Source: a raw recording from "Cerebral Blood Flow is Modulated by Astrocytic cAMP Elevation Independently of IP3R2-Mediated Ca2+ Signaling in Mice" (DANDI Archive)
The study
The authors ask whether a rise in cAMP in mouse cortical astrocytes changes blood vessel diameter, and whether that needs calcium release through the IP3 receptor type 2. bPAC, a bacterial enzyme that makes cAMP under blue light, is expressed in astrocytes by AAV.

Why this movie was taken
It is one of many recordings of bPAC and control mice given a 25 ms blue-light pulse; it was not chosen for what it shows and may be uneventful. Male C57BL/6j mouse, about 10 weeks, ketamine-xylazine anaesthesia; somatosensory cortex from above, one-photon macroscope. Left: fluorescence of a red astrocytic calcium indicator (brighter when calcium rises); vessels are dark, single cells are not resolved. Right: smoothed brightness change from the first 14 s (mid-grey none, white brighter, black dimmer; linear, -43.7% to +43.7%). Blood volume, movement and bleaching also alter brightness; neither motion nor bleaching was corrected. The excerpt runs 0-89.4 s, 150 frames, 0.6 s apart, each averaging 3 raw frames. The pulse is expected at about 14 s, but this time comes from the study's other recordings and is not stored in the file. Spatial scale not recorded; the picture may be rotated or mirrored.

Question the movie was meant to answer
Does the astrocyte calcium signal over the cortex change around the blue-light pulse, and if so when, where and in which direction?

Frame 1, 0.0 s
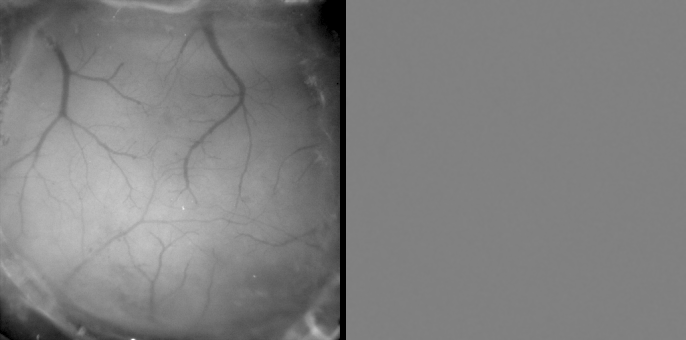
Astrocytes tile this patch of somatosensory cortex, and their endfeet wrap its vessels, so the cells sit between neurons and the blood supply. Their calcium rises largely when Gq-coupled receptors, such as those for noradrenaline, generate IP3, which opens IP3 receptor type 2 on the endoplasmic reticulum. Cyclic AMP is a separate messenger, known from other work to drive glycogen breakdown (PMC6981284) and to interact with calcium signalling. Here bPAC should let a brief blue pulse raise cAMP inside astrocytes directly, without a receptor, and the red indicator asks whether calcium follows. Ketamine-xylazine matters: the xylazine, an α2 agonist, suppresses noradrenaline release, and spontaneous astrocyte calcium activity is usually low under this anaesthesia.

At the start the astrocyte population is at rest. The change map is almost uniformly mid-grey, so calcium is close to its average for the first 14 s everywhere, with no local hot spot. The indicator's glow is strongest over the central cortex and extends toward one side of the window, which probably reflects uneven expression and illumination rather than higher calcium. Branching pial vessels stand out dark because their haemoglobin absorbs light and they lie over the labelled tissue; any dilation would therefore dim the signal nearby, independently of calcium.

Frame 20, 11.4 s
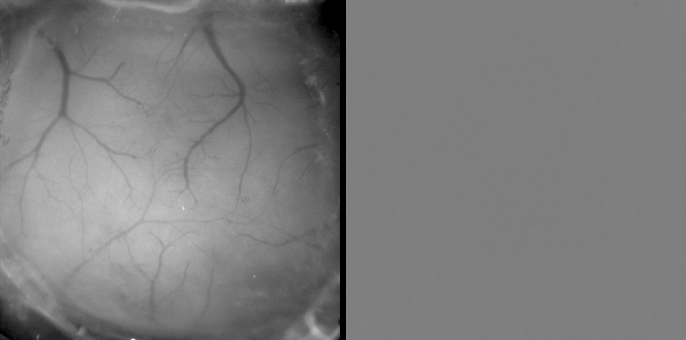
The astrocytes stay quiet through 11.4 s: the change map remains flat mid-grey over tissue and vessels alike, with no calcium wave, no local hot spot and no population-wide swing. At most the whole field is a shade dimmer than at the start, too slight and uniform to read as biology; slow bleaching of the indicator would do the same. The pial vessels keep the same visible calibre and branching, so blood volume is not masking a calcium change in any obvious way.

This fits the low noradrenergic drive expected under xylazine, although averaging over many unresolved cells would also hide small, unsynchronised events in single processes or endfeet. Because the map is referenced to these same seconds, it can show only that calcium is steady, not how high it sits. That steadiness gives a clean baseline just before the expected pulse, so a later widespread change should stand out.

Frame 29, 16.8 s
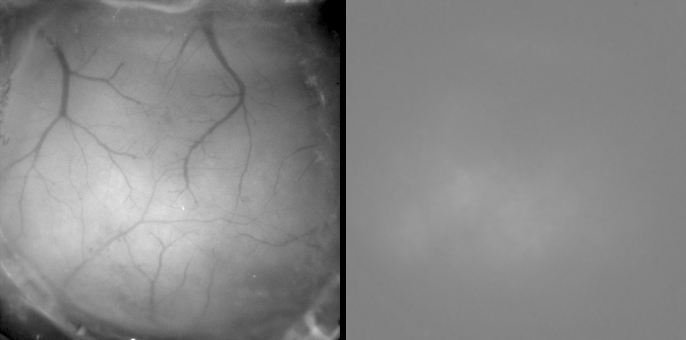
Astrocyte calcium has begun to rise over the central cortex, breaking the quiet baseline. The change map is still essentially flat at 15.6 s; by 16.2 s the central cortex is 2-5% above baseline, and by 16.8 s soft, merging patches reach about 11% at their strongest, fading toward the margins. The patches appear within about a second over a broad area, which suggests that many astrocytes respond together, not a wave spreading from one site. They overlap the region of strongest indicator glow, probably where viral expression or light delivery is best.

If the pulse came near 14 s, the lag of about 2 s fits bPAC making cAMP, which then promotes calcium release, perhaps by sensitising IP3 receptors or through Epac and phospholipase C; this movie cannot identify the route. In cultured neurons, cAMP-gated currents peak about 1.2 s after a brief flash on bPAC (PMC8522238), so cAMP is fast enough. Dilation would dim the tissue, and pial calibre looks unchanged, so blood volume does not readily explain the rise. Some red indicators brighten directly under blue light (PMC3586699), but two control mice of this study given the same pulse show no rise at this time, which argues against that here.

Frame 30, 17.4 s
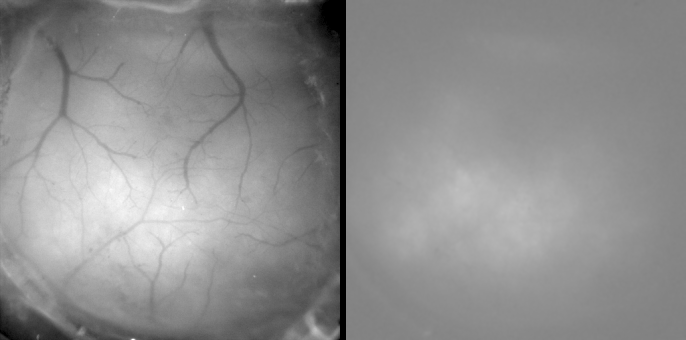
Astrocyte calcium is climbing steeply: within 0.6 s the strongest patches in the central cortex roughly double their rise, from about 10% to nearly 20% above baseline. The same patches intensify where they first appeared, and the tissue between and around them lifts too, so this still looks like many astrocytes releasing calcium nearly together rather than a front passing from cell to cell. Weaker gains now reach the outer cortex.

Such acceleration would fit regenerative store release, in which calcium helps open further IP3 receptors once cAMP, or something downstream of it, has brought the cells to threshold; that mechanism is a guess here. The uneven peaks probably reflect differing bPAC levels, light dose or cell readiness.

Growth across successive frames argues against light leaking from a 25 ms flash, and makes immediate photoactivation of the indicator less likely. The pial vessels show no clear calibre change, so the calcium rise is visible before any obvious vascular response.

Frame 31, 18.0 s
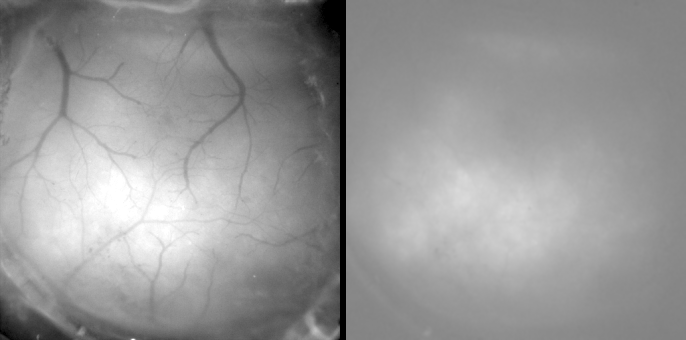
Astrocyte calcium keeps rising across the central cortex, with the strongest patches going from nearly 20% to almost 30% above baseline in 0.6 s. That is about the same absolute gain as in the previous step, so the rise is steep but no longer clearly accelerating. This weakens my earlier hint of regenerative release: steady store release across many cells, or staggered recruitment of cells within each patch, would fit equally well.

The same patches lead and keep their positions while the tissue around them lifts, so the population is still strengthening in place with no travelling front. A faint separate band near the far edge of the cortex also brightens, whereas a wedge between the two large vessel trees lags, probably through weaker expression or light dose.

The large pial vessels show no clear calibre change. Dilation would tend to dim the signal, so it cannot readily account for this gain.

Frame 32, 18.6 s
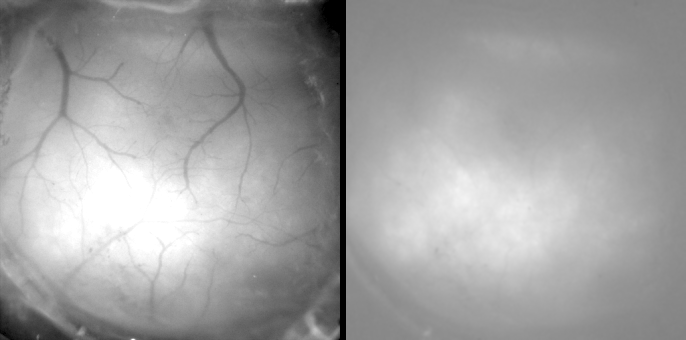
Astrocyte calcium is still climbing with no sign of a plateau: the strongest central patches go from nearly 30% to just under 40% above baseline, a third successive gain of about 10 points per 0.6 s. That near-constant pace suggests that calcium release, and perhaps recruitment of further cells, still outstrips clearance by SERCA and plasma-membrane pumps, though the indicator's own binding kinetics could also shape the slope. Several seconds after a 25 ms pulse, continued growth would fit a lasting intracellular signal, as bPAC's slowly decaying activity and accumulating cAMP would provide.

The same patches lead, the band near the far edge strengthens, and the wedge between the large vessel trees rises but still lags, so the response scales up in place without a travelling front. Fine vessel paths show faintly in the map as slightly weaker gains, which could mean diluted astrocyte signal over blood or a small blood-volume increase. The large pial vessels keep their visible calibre, but display clipping hides finer ones in the brightest tissue.

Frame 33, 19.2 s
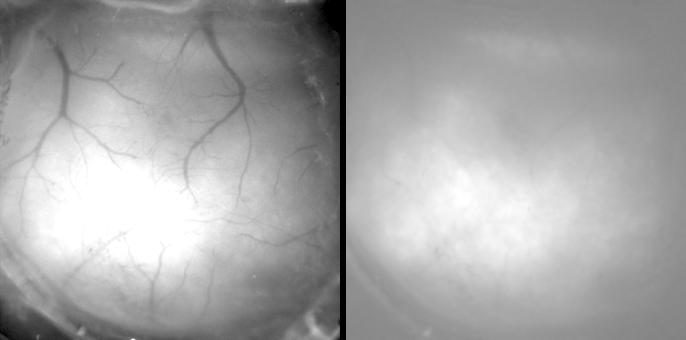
Astrocyte calcium is still rising, but perhaps less steeply: the strongest central patch goes from just under 40% to a little over 40% above baseline, and the surrounding responsive tissue gains roughly 5-8 points, compared with about 10 per step before at the strongest patches. The leading patch is now near the top of the map's range, so the tissue around it gives the better evidence of slowing. Store release may be starting to be balanced by SERCA and membrane pumps, or the indicator may be approaching saturation; one step cannot separate these.

The same astrocyte territories lead and merge more fully, while the wedge between the vessel trees still lags, so there is still no travelling front. Fine vessel paths stand out more sharply as lines of weaker gain. Unchanging blood absorption should largely cancel in a fractional map, so this means either unlabelled background light diluting the astrocyte signal there or slightly more blood. Large pial vessels show no clear calibre change.

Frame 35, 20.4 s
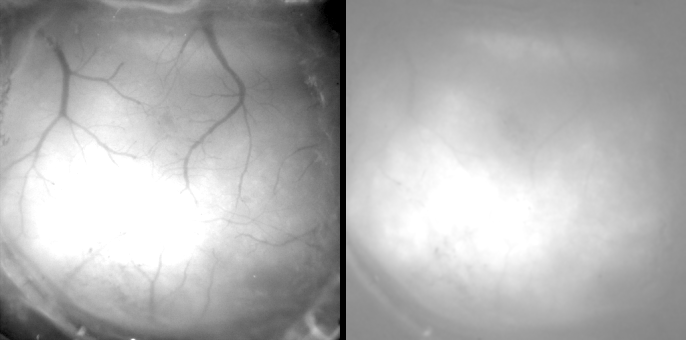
Astrocyte calcium is still rising across the responsive cortex, so the slowing I suggested at 19.2 s has not become a plateau. The leading central territory now exceeds the map's +43.7% limit, so its true height and pace are hidden. Tissue around it remains readable and keeps gaining through both 0.6 s steps, probably a few points each, so release still outpaces clearance there, perhaps by less than during the steepest climb. The clipped area widens mainly because neighbouring astrocytes that were already elevated cross that limit; this is not evidence of a spreading wave.

The wedge between the vessel trees and the band near the far edge also rise, so weakly responding regions follow the same time course at lower amplitude. The large pial vessels now show in the map as lines of weaker gain. Their visible calibre is unchanged, which favours astrocyte signal diluted by background light over the vessels, although a small blood-volume increase remains possible.

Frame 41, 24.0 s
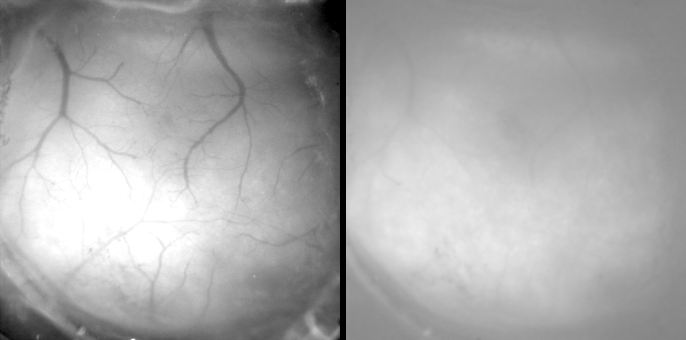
Astrocyte calcium passes its peak and starts to fall, so clearance now outpaces release. The central cortex turns over at about 21 s, the cortex as a whole at about 21.6 s and the outermost tissue at about 22 s, so the cells that rose first and highest also turn first, by a second or less. The leading central territory drops from above the map's limit to roughly 33% over baseline by 24.0 s. A territory flanking it, nearer one edge of the window, peaks at a little over 40% and is now the most raised, at about 35-37%. The wedge between the vessel trees and the far-edge band also fade, so the whole population is turning down nearly together, with no retreating front.

In cultured neurons, bPAC-evoked cAMP-gated currents take about 10 s to halve after a brief flash (PMC8522238), so cAMP probably lingers here too. A fall this early would therefore suggest that release is shutting off through IP3 receptor inactivation or partial store depletion while SERCA and membrane pumps clear calcium, but cAMP is not measured here.

Added blood absorption could contribute to the dimming. The large pial vessels keep their visible calibre, and the fine vessels reappearing centrally reflect reduced display clipping, so they are not evidence of dilation.

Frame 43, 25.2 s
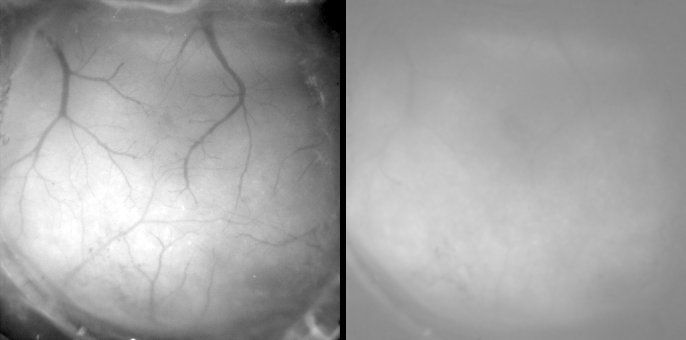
Astrocyte calcium keeps falling across the whole responsive cortex, so clearance still outpaces release. The leading central territory drops from about 33% to roughly 26% above baseline in 1.2 s, with loss in both steps. The flanking territory, now the highest, falls from about 35% to 29%, and the wedge between the vessel trees and the far-edge band fade at lower amplitude.

The central fall, nearly 4 points per 0.6 s, is much slower than the steepest rise of about 10. Losses are smaller in weakly responding tissue, as expected if SERCA and membrane pumps clear calcium in proportion to its level. The flanking cells do not fit so simply: they hold more calcium than the central ones yet lose less of it, about 3 points per step. Release may be lasting longer there, or clearance may be slower; slow unbinding from the indicator could stretch the decay everywhere but would not readily explain a regional difference.

Vessel lines in the map weaken as the surrounding signal falls. That favours astrocyte signal diluted over blood, since growing dilation should darken them. The large pial vessels show no clear calibre change, though a diffuse capillary blood-volume increase could still add to the dimming.

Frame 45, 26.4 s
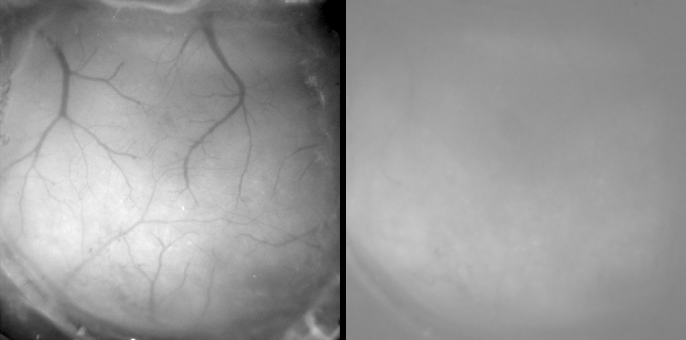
Astrocyte calcium keeps falling at about the same pace: the central territory drops from roughly 26% to just under 20% above baseline in 1.2 s, with similar losses in both 0.6 s steps. The flanking territory remains the most raised, at about 23%, and falls a little more slowly. The wedge between the vessel trees and the far-edge band come down at the same time, to about 6-8%, so the decline remains shared across the astrocyte population, with no retreating front.

Pumping proportional to calcium above its starting level, with release fully off, should make the losses shrink as the level falls. They have not clearly done so, which modestly weakens that simple picture. Release may still be winding down while SERCA and membrane pumps clear calcium, the cells may be heading for a level below the one they started from, or a growing capillary blood volume may be adding some dimming; the movie cannot separate these.

The vessel lines in the map have almost vanished along with the tissue signal, further favouring diluted astrocyte signal over the vessels. The large pial vessels keep their visible calibre.

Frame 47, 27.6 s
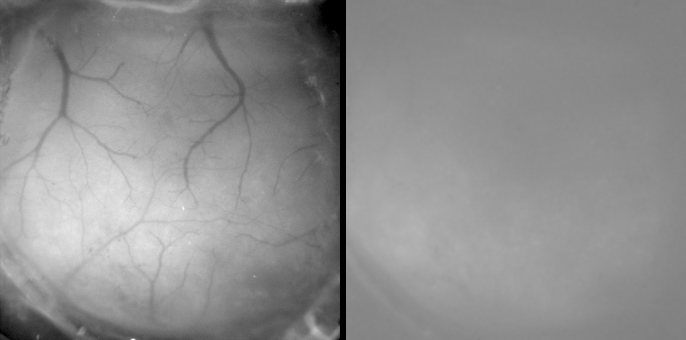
Astrocyte calcium is still falling, and in the central cortex the decline is just starting to ease: it goes from just under 20% to about 12% above baseline in 1.2 s, with steps of 3.5 and then 3.1 points against about 3.7 before. The flanking territory, now clearly the most raised, falls from about 23% to 16-17% at an unchanged pace of roughly 3 points per step. The wedge between the vessel trees and the far-edge band are only a few per cent above baseline, so the astrocyte population is still recovering together, with no retreating front.

Smaller losses at lower calcium are what SERCA and membrane pumps should produce once release is largely off. The central cells may have reached that stage slightly before the flanking ones, though the difference is small and slow indicator unbinding could contribute.

The large pial vessels keep their visible calibre, and their traces in the map have all but gone. Tissue remains above baseline, so nothing yet requires a blood-volume increase.

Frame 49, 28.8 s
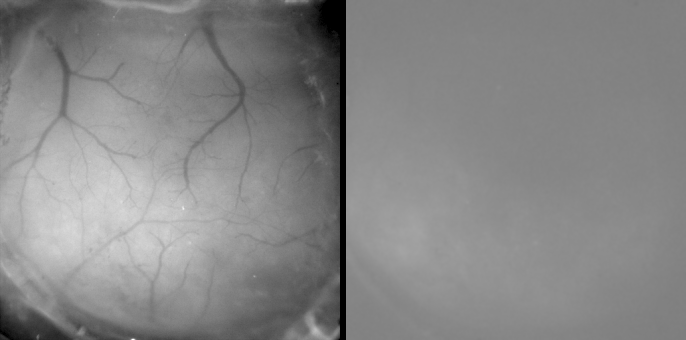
Astrocyte calcium is close to recovered over much of the cortex, with clearance still ahead of any remaining release. The wedge between the vessel trees and the far-edge band are now within a couple of per cent of baseline, and the central territory is down to about 7%. Only the flanking territory stays clearly raised, falling from roughly 17% to 11-12% above baseline over the two 0.6 s steps.

That loss of about 2.6 points per step is now easing there too, as expected if SERCA and membrane pumps remove less calcium as its level drops. The last raised cells did not start highest: the central ones rose further and their resting indicator glow is stronger. Slower clearance or a longer tail of release in the flanking cells is therefore more likely than a larger response, and a patch that fades steadily need not mean renewed release.

The large pial vessels keep their visible calibre. As the tissue nears baseline, an undershoot would be informative: it could reflect added blood volume, bleaching or calcium below rest, but none is clear yet.

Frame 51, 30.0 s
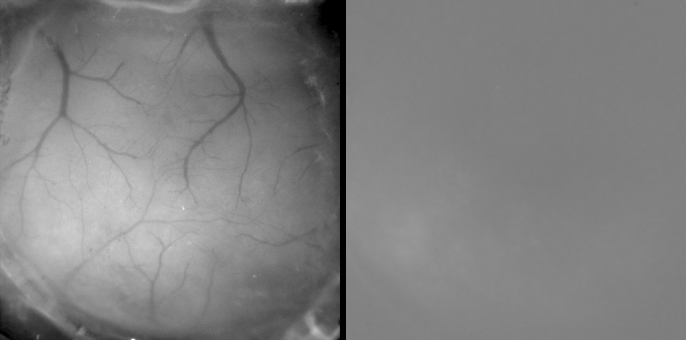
Astrocyte calcium is nearly back to its resting level, about 9 s after its peak. The last clearly raised territory, flanking the central patch, falls from 11-12% to roughly 7-8% above baseline over the two 0.6 s steps. The central territory is at about 3%, and the wedge between the vessel trees is now indistinguishable from baseline.

The loss, about 2 points per step, keeps shrinking as calcium falls, which further supports SERCA and membrane pumps clearing it with little release left. The residual patch fades in place without spreading or rekindling, so these cells are probably finishing the same response on a slower decay. If bPAC still sustains cAMP, as its slow decay in other systems suggests, that cAMP is no longer enough to hold calcium up; cAMP itself is not measured.

The large pial vessels keep their visible calibre. No region is convincingly below baseline yet, so an undershoot from blood volume or bleaching remains undetected.

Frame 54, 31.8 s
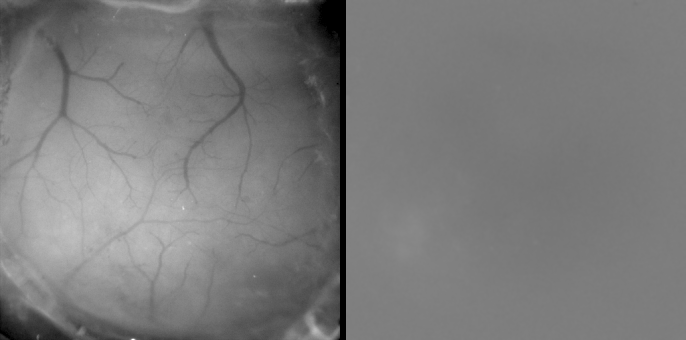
Astrocyte calcium has almost finished recovering. In the last raised territory, flanking the central patch, the signal falls from roughly 7-8% to about 3% above baseline over three 0.6 s steps. That is about 1.6 points per step, so losses keep shrinking as SERCA and membrane pumps bring these cells toward rest. The residual patch fades in place and shows no renewed release.

The central cortex, the vessel wedge and tissue beyond it now appear slightly below their starting brightness, by about 1-3%. This is the first hint of the undershoot I was watching for, and it deepens gradually across the interval. It is broad and does not trace the vessels, and the large pial vessels keep their visible calibre. Bleaching, added capillary blood or calcium below rest could each produce it. A lasting, steady drift would favour bleaching, whereas recovery would favour a blood-volume or calcium change.

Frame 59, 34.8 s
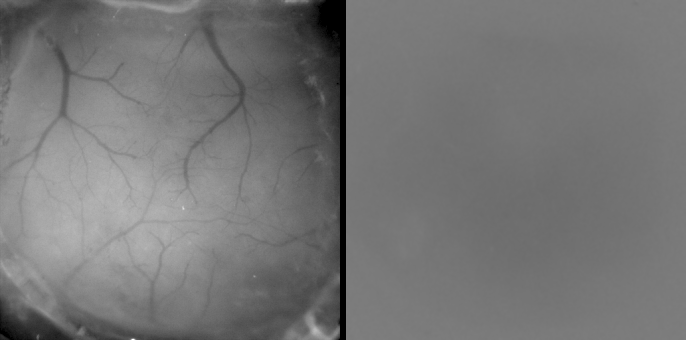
Astrocyte calcium has lost its last local elevation, and the cortex is moving into a broad undershoot. The residual flanking patch fades from about 3% above to about 2% below baseline by 34.8 s, remaining only slightly brighter than its surroundings, with no renewed release.

The central cortex and the tissue beyond the vessel wedge keep dimming gradually, from 1-3% to about 5-6% below baseline, while the margins change less. Bleaching alone fits this poorly: it would have to accelerate over the near-flat pre-pulse drift, and two control mice of this study had dimmed by only about 0.5-1% by this time. The undershoot overlaps the tissue that responded, and the signal slides through baseline without pausing, so added capillary blood or calcium below its resting level is more likely. The large pial vessels keep their visible calibre, and no strong vessel pattern shows in the map, so dilation is not demonstrated. If blood volume is increasing, it may already have made the calcium recovery look faster than it was.

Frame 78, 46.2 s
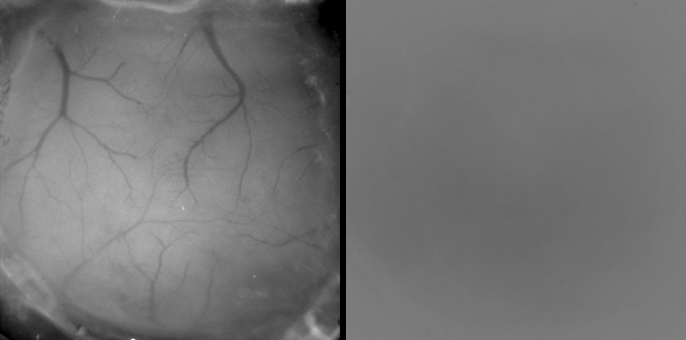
The astrocyte population stays free of new calcium release while the broad undershoot deepens, then levels off. The territory that recovered last joins the dimming, reaching about 4-5% below baseline by 38 s and 6-7% by 43 s, still a point or two brighter than the centre. The central cortex goes from about 5-6% to roughly 8% below baseline, with most of the loss before about 41 s and no further loss from about 43 s; the margins dim much less.

The depth of the dimming follows the size of the earlier rise closely from place to place, and the late fall runs into it as one smooth decay, with a time constant near 4 s centrally and somewhat longer in the last-recovering territory. That further weakens steady bleaching as the main cause and suggests a consequence of the response itself. Calcium pumped below rest, perhaps with stores refilling, or a sustained rise in capillary blood volume would fit. The trunks of both vessel trees are faintly less dimmed than the tissue around them, in about the same proportion as they gained less during the rise. Diluted astrocyte signal over blood explains both; dilation of those vessels would not, but diffuse capillary filling remains possible.

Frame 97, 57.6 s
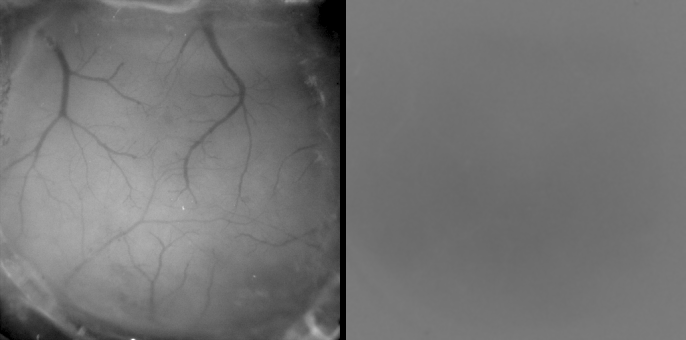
The astrocyte population shows no new calcium release, and its undershoot is beginning to ease where it was deepest. Averaged over several seconds, the central cortex lifts from about 7.4% to 6.7% below its starting brightness, while the margins stay near 2.8%. The change is slow and smaller than the eye can follow between neighbouring frames.

Bleaching alone should have kept lowering the signal, and in control mice of this study the central cortex dims slightly faster than the margins over the same seconds. Relative recovery of the centre therefore points to a reversible process in the tissue that responded. Calcium held slightly below rest, perhaps by pumping that lingering cAMP might enhance, or a capillary blood-volume increase would both fit. In other work, raised astrocyte cAMP has been linked to changes in vessel tone, but the large pial vessels here keep their visible calibre. The cells' failure to fire again also suggests that any remaining cAMP is insufficient to restart population-wide release.

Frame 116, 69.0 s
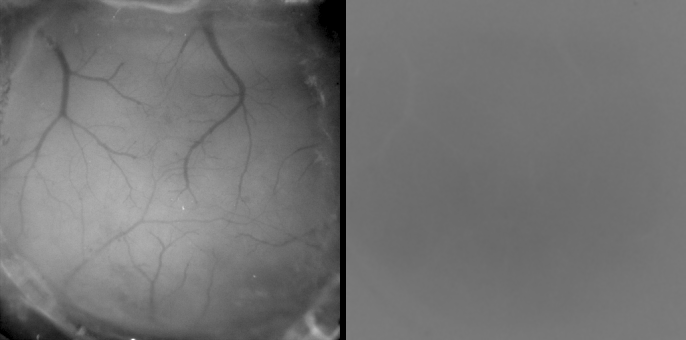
The astrocyte population stays in its undershoot, with no new calcium release. The central cortex remains about 7% below its starting brightness, while the margins keep slipping slowly, from about 2.8% to 3.2%. The gap between responding tissue and margins therefore goes on closing, as a slow local recovery partly hidden by field-wide bleaching would produce; control mice of this study show a similar slow downward drift without this closing gap.

The trunks of both large vessel trees show in the map as thin lines dimmed about half a point to a point less than the tissue around them. They were present at nearly this strength at 57.6 s and look clearest at 69.0 s only through frame-to-frame flicker. Astrocyte signal diluted over blood explains them: the trunks also gained less than their surroundings during the calcium rise, in roughly the same proportion. Trunk width stays within about 1-2% of its starting value, so neither constriction nor dilation of these vessels is needed, and they give no support to dilated trunks as the cause of the undershoot.

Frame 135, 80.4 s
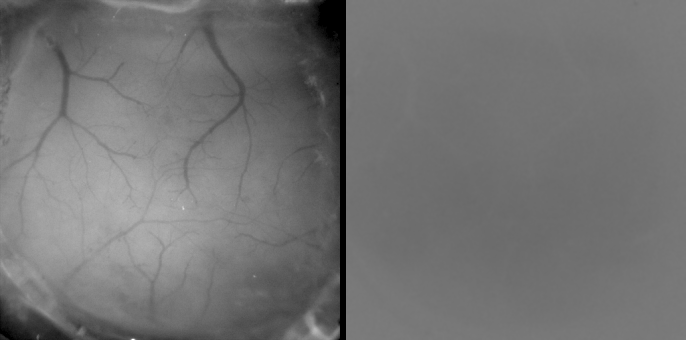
The astrocyte population shows no second calcium release about a minute after the peak. The central cortex stays roughly 7% below its starting brightness, while the margins slip a little further, to about 3.3%. The responding tissue is thus still recovering relative to the rest, by a few tenths of a point over this interval, against a slow field-wide loss that bleaching would explain.

The recovery has lasted more than 30 s, several times longer than the calcium rise itself. A slowly relaxing process, such as a lowered calcium set point returning to normal as stores and pumps readjust, or diffuse blood volume draining away, would fit; the movie cannot choose between them.

The vessel-trunk lines persist at about the same strength, apart from flicker, while the trunks keep their visible calibre and the tissue has not shifted measurably. Diluted astrocyte signal over the vessels remains the simplest reading.

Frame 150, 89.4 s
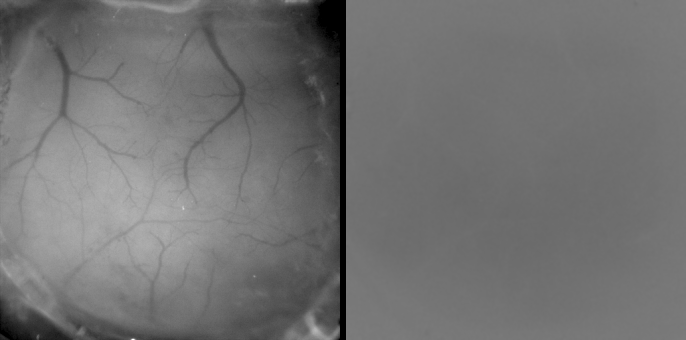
The astrocyte population ends the excerpt still dimmed, with no further calcium release. The central cortex is about 6.5-7% below its starting brightness and the margins about 3.5%, so the gap between them has shrunk by roughly a third since the mid-40s. In control mice of this study that gap widens slowly instead, so the dimming here contains a local, reversible part on top of bleaching. The faint vessel-trunk lines persist while trunk width stays within 1-2% of its start, as diluted astrocyte signal over blood would give.

The astrocyte signal therefore did change: one broad, nearly synchronous rise, beginning at about 16 s and peaking near 21-22 s, mostly recovered by about 32 s, then a dimming that eased slowly but lasted to the end. The rise is probably calcium released from stores after bPAC made cAMP; control mice given the same pulse show no such rise, but this recording has no test of IP3 receptor type 2. The dimming is harder to assign: calcium below rest and diffuse added blood both remain possible, with some bleaching, and a calcium-insensitive reference signal would be needed to separate them.

